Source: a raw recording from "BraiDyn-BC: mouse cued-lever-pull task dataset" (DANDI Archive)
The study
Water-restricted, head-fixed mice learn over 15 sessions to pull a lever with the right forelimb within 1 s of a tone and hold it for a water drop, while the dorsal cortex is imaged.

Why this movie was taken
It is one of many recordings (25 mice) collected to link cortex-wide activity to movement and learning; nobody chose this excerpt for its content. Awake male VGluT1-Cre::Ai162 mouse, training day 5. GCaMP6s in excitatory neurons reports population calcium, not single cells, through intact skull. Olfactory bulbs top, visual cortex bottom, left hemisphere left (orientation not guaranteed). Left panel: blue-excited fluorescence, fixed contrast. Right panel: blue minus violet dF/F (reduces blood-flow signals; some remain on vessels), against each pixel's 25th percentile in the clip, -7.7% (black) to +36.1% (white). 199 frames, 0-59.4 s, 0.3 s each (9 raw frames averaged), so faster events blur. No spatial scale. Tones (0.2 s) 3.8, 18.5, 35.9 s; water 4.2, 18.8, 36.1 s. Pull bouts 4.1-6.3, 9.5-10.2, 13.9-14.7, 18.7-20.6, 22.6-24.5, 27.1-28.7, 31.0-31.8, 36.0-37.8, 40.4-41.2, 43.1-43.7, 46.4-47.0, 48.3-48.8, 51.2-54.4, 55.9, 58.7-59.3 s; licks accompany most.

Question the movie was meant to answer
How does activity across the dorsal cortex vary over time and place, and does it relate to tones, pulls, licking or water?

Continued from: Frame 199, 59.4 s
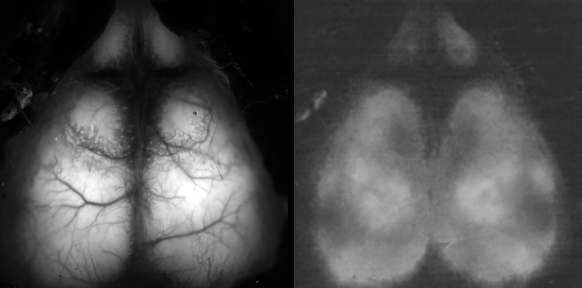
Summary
The dorsal cortex of this mouse alternated between shared activation around lever pulls and deep quiet between them. GCaMP6s pools calcium from many excitatory neurons and trails their spiking. Frontal motor cortex often rose first (12.9-13.8, 17.4-18.6, 45.6-46.2, 51.0, 58.5 s), several times before any lick and with little body movement, compatible with preparation, arousal or whisking. Lateral, probably orofacial or whisker, spots peaked with lick bouts. Probable limb and trunk somatosensory cortex then dominated both hemispheres (21.0, 24.9, 38.4, 47.4 s), as limb or postural feedback would predict, with slow calcium decay prolonging it. It was strongest, at or above 30%, from 54.0 to 56.4 s, around and after the end of the longest pull, when body load was highest. Quiet followed within roughly 1-2 s of many releases, deepest in frontal and anterolateral cortex (42.6, 58.2 s). "Below baseline" means below each pixel's 25th percentile, not inhibition, and imperfect blood correction may exaggerate some swings. Image motion was too small to explain them; debris brightening followed the cortex, probably as scattered light.

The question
The movie answers this partly. Activity varies strongly over time and place, from a frontal pattern (18.6 s) to limb dominance (54.6 s) to quiet (42.6 s), and it relates to movement rather than to tone or water, since similar sequences accompany uncued, unrewarded pulls. Limb signal, averaged over 2 s, follows body load closely (r = 0.88) and the fraction of time pulling only weakly (r = 0.31); frontal cortex follows body load hardly at all. Two other recordings of this mouse show the same limb relation (r = 0.74 and 0.91). Licking and pulling usually coincide, but a lick-free pull (48.3 s) and the lick-free stretch of a long pull (52-54.4 s) lacked the frontal and lateral rise, which returned with licks after release (54.7-55.1 s). Licks are not its only cause: both regions were active at 3.3 s without any, and in a rest recording they were active around lick-free pulls. Effects of tone and water cannot be excluded: there are three trials, with tone, pull and water within about 0.4 s.

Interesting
First, the olfactory bulbs trail limb cortex by about 0.3-0.6 s, can outlast it (33.3, 42.6 s) and peak when body load does (56.4-56.7 s). This could be sniffing tied to body movement. I am fairly sure of the timing and unsure of the cause, since respiration during locomotion also raises oxygenation in the bulb [PMC6893036]. Respiration recording, nostril block and a GFP control would test it.

Second, frontal cortex was active before all three tones (2.7, 17.4, 34.5 s) while the body was nearly still. Anticipation is tempting, but the level is not clearly above random alignment in this clip, and a later recording of the same mouse, with eight tones, shows no excess. Frontal activity in stillness, whatever the cue, is the safer reading. Many trials, with pupil and whisker video, would test it.

Third, probable visual cortex stays active while frontal and lateral cortex is quiet (26.1, 50.1 s), sometimes as a one-sided focus. Visual input, arousal or spontaneous activity could sustain it. The regional difference is convincing, its meaning a guess. Recording in darkness with retinotopic mapping and pupil tracking would help.

